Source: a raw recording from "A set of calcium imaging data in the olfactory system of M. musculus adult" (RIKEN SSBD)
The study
Two-photon GCaMP imaging in living adult mice, at several stages of the olfactory system, compares activity during nasal airflow (natural breathing, artificial sniffing or continuous flow) and during odors at several dilutions.

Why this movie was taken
It is one trial of a series pairing the same odor with periodic or continuous airflow. It was not chosen for what it shows and may be uneventful. Filmed: olfactory bulb mitral/tufted cells (dendrites in glomeruli, inferred); GCaMP variant not recorded. From file labels: 'Hex' (hexanoic acid or hexanal) 1:100, periodic airflow, one artificial sniff per 0.6 s (inferred). Stimulus times are not recorded; odor onset near 54 s is only inferred from sampled trials of the series. Both panels show the same 509 x 24 µm strip, 0.66 µm per pixel. Top: fluorescence (gray), fixed contrast, gamma 0.8, lightly smoothed. Bottom: dF/F against the 47-52 s mean, 4 µm blur, detector offset not subtracted: black no change, red +30%, yellow +80%, white +150% or more, blue -25%, cyan -50%. 207 frames, 0.106 s apart, each the mean of 3 scans, covering 47.0-68.8 s of a 76 s recording. No motion or bleaching correction, so tissue movement can mimic signal changes.

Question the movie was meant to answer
Does mitral/tufted fluorescence change with the sniff cycle or around the inferred odor time, and if so where, when and in which direction?

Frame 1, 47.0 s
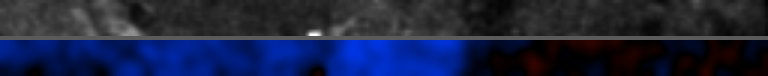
Mitral and tufted cells are the output neurons of the olfactory bulb. Each typically sends its apical dendrite into one glomerulus, where axons of sensory neurons sharing one odorant receptor release glutamate onto it, while periglomerular and short-axon cells shape that input by inhibition. GCaMP reports the calcium that enters as these dendrites depolarize. In other work, airflow without added odor drives sensory axons in about half of all glomeruli, with strength depending on the receptor type (PMC13116878), so glomeruli can follow the sniff before any odor arrives. Here air is drawn about every 0.6 s, and the trial asks how hexanal or hexanoic acid changes that rhythm.

At this moment, well before the inferred odor time, the dendrites in about 60% of the strip hold less calcium than their own 47-52 s average. The deepest deficit, about 15-20%, fills a compartment roughly 85 µm wide with an abrupt edge, close to the 78 µm median diameter of a mouse glomerulus (PMC12686850); the neuropil beyond it sits near average. These glomeruli are probably in the trough between sniff-driven inputs, while their neighbour is weakly coupled to airflow. The even, sharply bounded drop argues against tissue movement alone, but one frame cannot separate a sniff trough from slower drift. A compact, very bright structure, perhaps a cell body, stays near its average.

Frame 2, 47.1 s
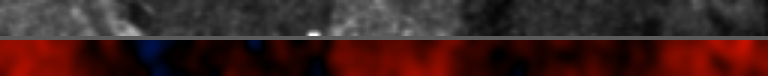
Mitral and tufted dendrites in several glomeruli take up calcium together within about 0.1 s, as expected if one sniff drives many sensory axons at once and their glutamate depolarizes the dendrites. The sharply bounded glomerulus swings from about 18% below its average to about 13% above, and the neuropil at the near end of the strip rises from slightly below average to about +18%. The stretch between them only recovers to about average, so it is rising less or later.

The far end climbs from near average to about +17%, while the neuropil separating it from the bounded glomerulus barely changes. The earlier idea of a weakly airflow-coupled neighbour therefore holds only for that intervening part. This patchiness, with the compact bright structure and oblique process staying in place, argues against lateral movement, though a focus shift remains possible. So fast a jump makes slow drift an unlikely cause; recurrence about every 0.6 s would tie it to the sniff.

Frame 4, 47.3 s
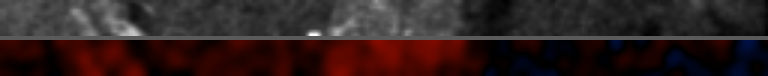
The sniff-driven calcium wave crests and recedes at different times in different glomeruli. The far end has already passed its highest value, dropping from about +17% to average. The near end holds its rise one frame longer, then falls most of the way back within about 0.1 s. The sharply bounded glomerulus climbs further, to about +22%, and is still about 12% up as its neighbours empty. The stretch before it rises modestly and late, to about +10%, settling the earlier question: it was both delayed and weaker. The oblique processes near the near end also stay raised.

Such staggering probably reflects how quickly each glomerulus's sensory axons respond to airflow, and how soon local inhibition cuts its mitral and tufted cells off. A focus shift would tend to act everywhere at once, so these differing phases weaken that explanation. The near end's collapse is fast but not implausible for a quick indicator: GCaMP6f decays in about 150 ms in cortical neurons (PMC7378796), although the variant used here is unknown.

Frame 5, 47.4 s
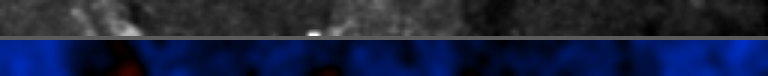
Nearly every glomerulus in the strip now drops within a single 0.1 s step to below its own average, ending the first high phase about 0.3 s after it began. The sharply bounded glomerulus falls from about +12% to -7%, both ends of the strip sink to about -15%, and even the neuropil that scarcely rose dips by about 6%. The oblique processes and the compact bright structure stay close to average, so the loss of signal is uneven.

Falling glutamate input plus periglomerular inhibition would probably let the dendrites repolarize and clear calcium. The near and far ends and the bounded glomerulus lose similar amounts in this step, each about 15-20 points, at a pace that calcium clearance and a fast indicator can account for. The processes keep their position, so nothing here requires tissue movement, although a shift in depth locked to the air pulse cannot be excluded. If this is the trough of a 0.6 s cycle, the dendrites should refill near 47.7 s.

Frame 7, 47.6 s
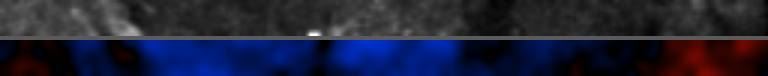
A new wave of calcium entry begins in the mitral and tufted dendrites, again starting at different times in different glomeruli. The trough first deepened to about 18-24% below average at both ends and in the sharply bounded glomerulus. Then, within about 0.1 s, the far end jumped to about +9% and the near end refilled to around average. The bounded glomerulus and the stretch before it recovered only partly and remain about 11-13% low.

The far end also peaked first in the previous wave, and the bounded glomerulus again lags, much as it did at 47.0 s, about 0.6 s earlier. A repeated order at the expected interval favours sniff-driven input, with each glomerulus's latency probably set by its sensory axons and local inhibition. One repeat is thin evidence, and pulse-locked tissue movement would recur too. The oblique processes also sank by about 12% at the trough's bottom, so the drop was strip-wide, but its depth still differed several-fold between compartments.

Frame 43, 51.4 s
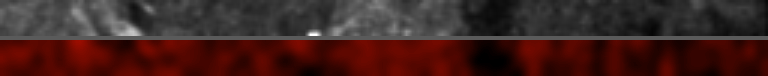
The mitral and tufted cells are still cycling with the artificial sniff about six cycles later, with a period of 0.60 s. In the latest cycle their dendrites fell from a strip-wide high to a trough about 0.3 s later, and by now, 0.6 s after that high, calcium is up again almost everywhere. The order also persists over these cycles: the far end crests first, the near end about 25 ms later, the bounded glomerulus about 70 ms later and the stretch before it last, at about 90 ms. The ends are already fading, while the stretch is still rising at about +10%.

This stable sequence strengthens the case for sniff-driven input, with latency probably set by each glomerulus's sensory axons and inhibition. In companion trials with continuous airflow the same dendrites show no such rhythm, so it depends on the air pulses. Pulse-locked focus shift could still add to it, although the processes show no measurable sideways movement between crest and trough. The trough reached about -25%. The neuropil beyond the bounded glomerulus follows weakly, now about 9% up, leaving only a dim gap flat. No lasting shift in the rhythm or tissue position is evident before the inferred odor time.

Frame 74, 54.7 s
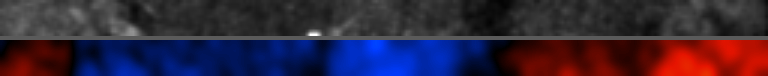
The mitral and tufted cells still follow the artificial sniff, and around the far end they may now be responding more strongly near the inferred odor time. The far-end dendrites have jumped from about 16% below average to about +25% within one 0.1 s step, above every earlier sniff crest there, the largest of which was about +17%. The adjoining neuropil, flat or slightly low over the last few frames, joins it at about +11%, although at this early stage of earlier sniffs it was still near or below average. The bounded glomerulus is still about 19% low.

The first odor-driven sensory input is the likeliest cause, because it is the normally weak, late neuropil that has moved early. Still, this is a single frame and sniff-phase sampling could exaggerate it. Only repetition over coming sniffs would show a lasting change. Just before, the bounded glomerulus crested near +24%, much as at 47.2 s, so its sniff response had not clearly changed, and the stretch before it again lagged, still raised as the glomerulus faded. The oblique processes keep their position, arguing against lasting lateral displacement.

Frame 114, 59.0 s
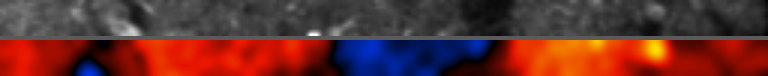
Odor has most likely arrived: at about 54.8 s the neuropil between the dim gap and the far end, about 80 µm wide, began to act as one sharply bounded glomerulus, and its mitral and tufted dendrites climbed past +140% within about 0.3 s. Every sniff since has driven it again, with a rise of about 0.2 s and a slower fall. Its crests have eased from about +150% or more to about +130%, and its calcium between sniffs from about +70% to +40%, as modest sensory adaptation would produce. A compact round structure at its edge, probably a juxtaglomerular cell body, does the opposite, its crests growing from about +70% to over +100% and its floor from about +30% to +55%.

The stretch before the originally bounded glomerulus also builds up, from crests near +30% to nearly +60%, and now stays raised between sniffs while cresting about 0.2 s after the responder. Calcium that outlasts each sniff, or recurrent excitation and slow input, could sum this way. Both ends and the originally bounded glomerulus peak higher too, now near +45-60%, yet they fall back slightly below baseline. Such selectivity and opposite trends argue against focus shift alone, although small patches that stay dark allow some displacement. The far end, which rose first at 54.7 s, is therefore not the main responder.

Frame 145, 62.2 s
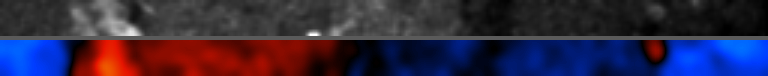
The odor drive has stopped, and the mitral and tufted cells have split into glomeruli that lost their sniff rhythm and glomeruli that kept it. The strongest responder gave its tenth crest, still about +125%, at 60.3 s; the next, due near 60.9 s, never came, and its calcium decayed with a time constant near 0.2 s to about 10-15% below baseline. It has no clear sniff peak since, though its juxtaglomerular cell body remains slightly raised. So abrupt an end after steady crests points to odor removal rather than adaptation, and companion trials also stop after ten crests. Both end glomeruli sank to about 30-36% below baseline and barely pulsed for the first second, and by now they swing about 10 points.

Air is evidently still pulsing, because the originally bounded glomerulus swings from about -33% to just below baseline. The stretch before it keeps cycling and outlasted the odor, cresting roughly 0.2 s later than the bounded glomerulus, but its crests are shrinking from about +60% to below +30%. Depressed sensory axons, or lingering inhibition from periglomerular and granule cells, could hold the others down; this movie cannot separate them. Such selective loss makes shared pulse-locked movement a weak explanation for the rhythm. The processes beside the near end brightened together with the stretch, which suggests that they share its drive.

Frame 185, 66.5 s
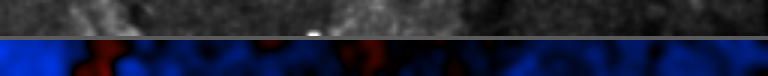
The mitral and tufted cells are returning toward their pre-odor rhythm, with glomeruli recovering unevenly. The far end, which barely pulsed just after the odor, regained most of its swing by about 64 s and again rises early with each sniff, from about -25% to baseline. The near end recovers more slowly, pulsing between about -34% and -10%, roughly half its earlier swing. The originally bounded glomerulus swings from about -27% to +10%, cresting slightly after the far end, and the stretch before it still refills last. Sniff-driven input is probably returning as inhibition fades or sensory axons recover.

The stretch lost its raised calcium by about 63.5 s and now cycles below baseline, and the juxtaglomerular cell body is back near baseline from about 64 s, as expected if odor drive has waned. The strongest odor responder is slightly low and swings by only about 10 points, little less than its weak pulse before the odor. The processes beside the near end are no longer persistently bright, so they give no evidence for a lasting focus shift. A patch at their edge has darkened steadily since about 62.8 s to nearly 30% below baseline, having been well above it during the odor. Because its rise and fall were gradual, reduced activity is as plausible as a small displacement.

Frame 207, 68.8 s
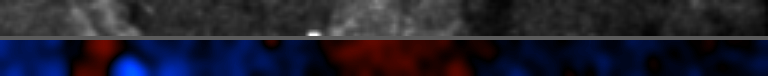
The originally bounded glomerulus has regained roughly its pre-odor sniff response: in the last few cycles its mitral and tufted dendrites swing by about 35-45 points, from about -30% to between +9 and +15%, against about 45 points near 47 s, but around a lower mean. The far end again fills first, rising from about -21% to +5% within 0.2 s of the trough, and is already fading while the bounded glomerulus remains high. This restored order suggests that sensory input and local inhibition are resetting towards their airflow-driven pattern.

Recovery is incomplete. The near end, the stretch before the bounded glomerulus and the strongest odor responder all pulse but peak about 3-11% below baseline; the stretch still refills last. The responder's swing of about 10 points is small, as it was before the odor. Lingering inhibition or sensory adaptation could hold these dendrites low. Permanent bleaching is unlikely, since the companion periodic trial starts with these regions as bright as this one did. The dark patch beside the near-end processes persists through every sniff phase, but it recurs after odor in that trial and is bright again at its start, so a reversible fall in activity is at least as likely as displacement.

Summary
Sensory axons drive mitral and tufted dendrites within each glomerulus, while local interneurons shape that drive. From 47.0 to 54.7 s, calcium rose and fell every 0.60 s, matching the artificial sniff. The far end crested first, then the near end, the sharply bounded glomerulus and last the stretch before it, all within about 0.1 s. At about 54.8 s, the glomerulus next to the far end suddenly became the strongest responder, probably to odor. It gave ten sniff-locked crests, easing from about +150% or more to +125%, riding on calcium that stayed raised between sniffs. Meanwhile the stretch and a probable juxtaglomerular cell body built up from sniff to sniff. Drive collapsed between 60.3 and 60.9 s, which favors odor removal. Afterward both end glomeruli sank to about 30-36% below baseline and barely pulsed, the bounded glomerulus kept cycling, and the stretch stayed raised until about 63.5 s. By 66.5-68.8 s the airflow rhythm was largely restored, though several glomeruli peaked below baseline.

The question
Yes for this trial, with odor timing inferred. Fluorescence changes with a 0.6 s period before, during and after the odor. Before it, the swing is about ±20% at the ends and in the bounded glomerulus, about ±15% in the stretch and about ±5% in the later responder. The rhythm is absent before odor in companion trials with continuous airflow, so it depends on the air pulses, and its glomerular order repeats in a second periodic trial. No sideways tissue movement was measurable between crest and trough; a small pulse-locked focus shift cannot be excluded without a sniff trace or reference dye. From 54.8 s calcium rises most in the glomerulus next to the far end; the ends and bounded glomerulus gain higher peaks, first near +55-80%, but fall back close to or below baseline. After about 60.9 s the direction splits: both ends go about 30% low while the stretch stays high for some 2.5 s. The companion trials also show ten odor crests and then an undershoot at both ends.

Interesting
1. Over ten sniffs the main responder declines modestly (crest about 160 to 125%, floor about 70 to 37%), while the stretch's cycle average grows from about +16% to +46% and the juxtaglomerular cell body's crest from about +70% to +110%. Sensory adaptation could explain the decline, and summing calcium or recurrent excitation the growth. I am confident in the pattern, not the cause. Glutamate imaging at several odor dilutions could separate these.

2. The probable juxtaglomerular cell body stays raised until about 63-64 s, while nearby neuropil falls below baseline from about 61 s. It may keep firing, perhaps as an external tufted cell, or clear somatic calcium slowly. The second periodic trial repeats the delay and the continuous-air trials scarcely show it. Confidence is moderate that it outlasts the neuropil and low on its identity. Targeted recording with cell-type labelling would test this.

3. Both end glomeruli lose most of their sniff rhythm after the odor (swing about 5 points against 35-45), while the bounded glomerulus, driven almost as hard by the odor, keeps more than half of its own. Rebound inhibition or depressed sensory release could be selective in this way. Confidence is fairly high, since the loss recovers over seconds and the regions are bright again at the start of the next periodic trial, which argues against bleaching. Simultaneous sensory-axon imaging, a calcium-insensitive reference dye and local GABA-receptor block would distinguish the causes.

